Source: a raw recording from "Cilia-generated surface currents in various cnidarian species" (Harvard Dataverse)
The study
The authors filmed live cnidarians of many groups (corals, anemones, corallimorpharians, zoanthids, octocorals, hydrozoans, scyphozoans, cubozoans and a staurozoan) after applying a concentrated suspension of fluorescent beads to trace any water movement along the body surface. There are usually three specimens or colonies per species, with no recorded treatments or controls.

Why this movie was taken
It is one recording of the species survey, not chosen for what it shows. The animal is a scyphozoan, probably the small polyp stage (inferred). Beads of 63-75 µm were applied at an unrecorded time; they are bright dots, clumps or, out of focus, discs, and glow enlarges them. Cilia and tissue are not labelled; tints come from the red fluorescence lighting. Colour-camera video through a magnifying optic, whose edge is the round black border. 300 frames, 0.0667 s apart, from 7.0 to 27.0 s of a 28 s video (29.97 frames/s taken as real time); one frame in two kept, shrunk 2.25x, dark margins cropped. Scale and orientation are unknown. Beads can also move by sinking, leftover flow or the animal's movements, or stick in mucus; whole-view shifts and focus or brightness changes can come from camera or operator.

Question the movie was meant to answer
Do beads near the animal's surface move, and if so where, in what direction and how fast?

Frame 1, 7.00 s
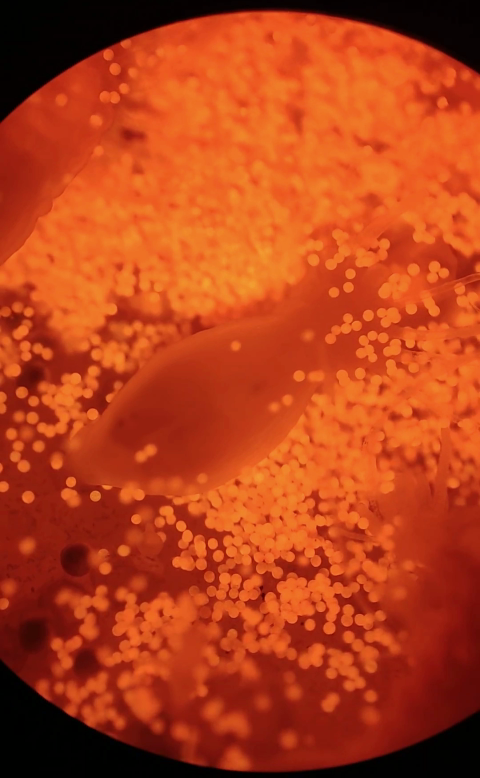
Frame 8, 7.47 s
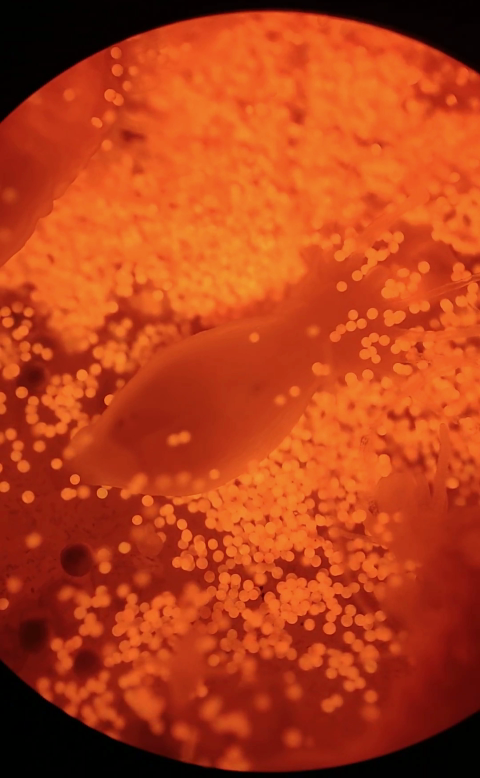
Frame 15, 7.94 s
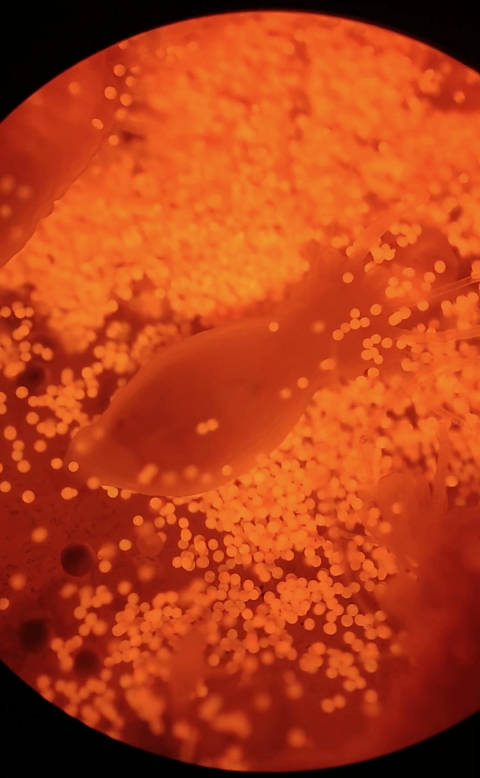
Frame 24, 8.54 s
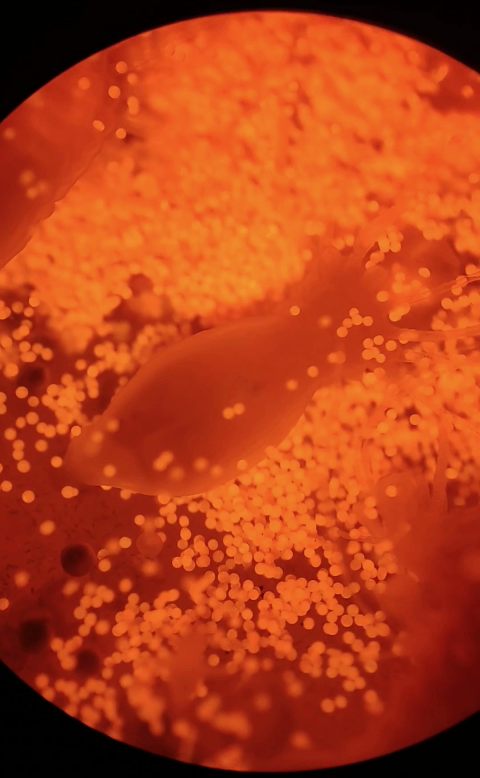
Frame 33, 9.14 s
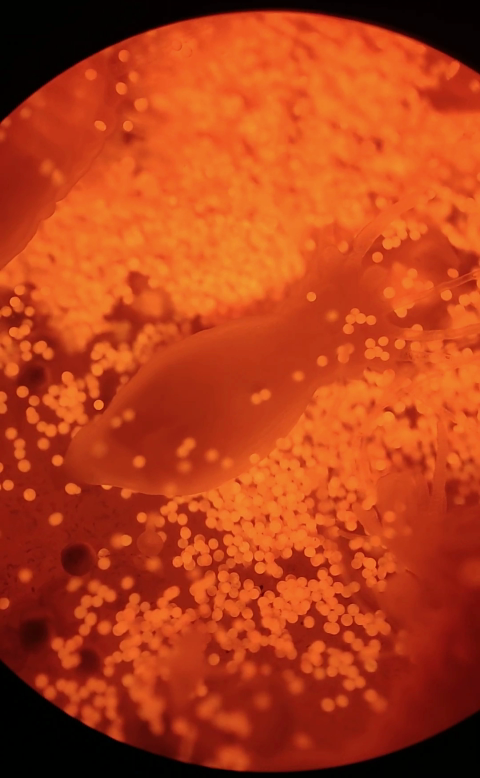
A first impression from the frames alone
Mouthward surface stream on what is probably a jellyfish polyp, following each body's own axis. Seen: beads cross the still trunk for 20 s, successive particles round the foot and follow the opposite flank, and beads beside two neighbours run along their own differently angled bodies near 10.5 s. Established: cnidarian epithelia can carry cilia, and scyphozoan polyps are usually described as catching prey with tentacles. Inference: the column epidermis may be a ciliary conveyor supplying the crown or cleaning the wall. Caution: several beads on the dish floor near the foot first drift roughly parallel to this polyp's axis, so ambient flow may add to the stream.

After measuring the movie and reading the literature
Jellyfish polyps sweep beads from foot to mouth
Tiny beads glide along the body of a small jellyfish polyp from its foot to its mouth end while beads on the dish floor come to rest, which is the ciliary surface current that the source paper already reports for this species.

What cannot be tested comes first: there is no dead polyp, arrested cilia or filmed beat, so the cause is not proved by these movies. The motion itself is clear.

A scyphozoan polyp lies across the field with its foot at lower left and crown at upper right. After registration to settled floor beads, 25 of 26 trunk tracks ran mouthward and none footward, at about 25-38 px/s in the first 7 s. A tracker that also accepts defocused beads gives 27 mouthward, 1 footward and 31 still, the still ones mostly on the outline among settled beads. One bead kept going from frame 70 to 299. Late tracks are few and slower.

Leftover flow was the serious rival. Beads near the foot did drift roughly along the axis at first, as the first reader warned, but the floor came to rest at 0.3 px/s while trunk beads continued. Beside the lower-right neighbour the stream ran at a median of 103 degrees, with 1 of 24 moving tracks near the central direction. The upper-left neighbour does not help: 15 of 25 of its tracks match the central direction. So the claim that each stream follows its own body rests on one of two neighbours here, and on two polyps in specimen 1 at 47 and 22 degrees.

The stream recurs in all three other movies: the second take of specimen 3 (40 of 50 early tracks), specimen 1 (83 against 2, and 76 against 1) and, less cleanly, specimen 2 (44 toward the crown and 13 away of 70 on its right flank; none of 51 floor tracks).

A bump shook the dish. Floor beads followed it almost fully, over-trunk beads less (0.45, interval -0.02 to 0.66), so they were probably waterborne rather than glued to tissue.

Projection matters. One flat view hides height: a few defocused beads move footward, and some then reverse into the stream. Oblique sinking explains this most simply; a return flow is possible, not shown. Projection, frame subsampling or shake cannot produce the stream itself, since floor beads in the same frames stay still.

The explanation is already published from these data. Koch et al. (PMC13111671, opened) report foot-to-mouth currents on scyphozoan polyps, long, straight, fast tracks in S. meleagris and a highly ciliated polyp surface. By its caption, Fig. 2 plots this species; I could not view it. They decline to assign functions, so feeding or cleaning stays untested. Real and well supported, but not new.

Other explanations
1. Leftover flow from pipetting as sole cause, ~3%; a real contributor early. For: near-foot drift at 48-53 deg; the few moving floor beads in specimen 1 at 46 deg; upper field also drifts at 40-63 deg, which could equally be water drawn along. Against: floor falls to 0.3 px/s while a trunk bead continues at 17 px/s; lower-right stream at 103 deg.
2. Sinking or sliding on a tilted animal, ~1% for the main stream. For: defocused beads do move at -90 to -139 deg. Against: nearly opposite to the stream.
3. Animal movement or dish shake, <1%. Against: trunk outline still, shake oscillatory and gone by about frame 110.
4. Sliding mucus sheet as main carrier, ~5%; would still be ciliary. Against: 25 of 232 overlapping trunk pairs changed order along the axis, so no single rigid sheet; weak shake coupling. A shearing mucus layer is not excluded.
Reversing beads: oblique sinking then capture by the stream ~80%; footward return flow ~15%; other ~5%.

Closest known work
PMC13111671 (opened): same species, same dataset, same foot-to-mouth current, with cilia staining. Left as new: nothing in the main finding; only a within-frame comparison of neighbours and the shake comparison, both confirmatory. PMC7200650 (abstract only, not opened): coral ciliary vortices tested with arrested cilia; different animal and flow form. PMC6189993 (abstract only, not opened): Vorticella oral cilia drive a feeding flow; unrelated organism.

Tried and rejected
Whole-region phase correlation at the foot and upper-left body followed beads, not tissue. Registration on trunk spots was unstable in frames 0-40. Floor registration leaves a zigzag in trunk tracks because those beads do not fully follow the shake. First specimen-2 registration drifted and gave false streaks; redone on a dark mark, leaving floor tracks at about 3 px/s residual. An earlier claim that the trunk beads follow the shake at 0.54 was too precise; the per-track interval reaches zero. Late footward beads as a contradiction of the stream: rejected, since those followed start out of focus and the best-seen one reverses once sharp.

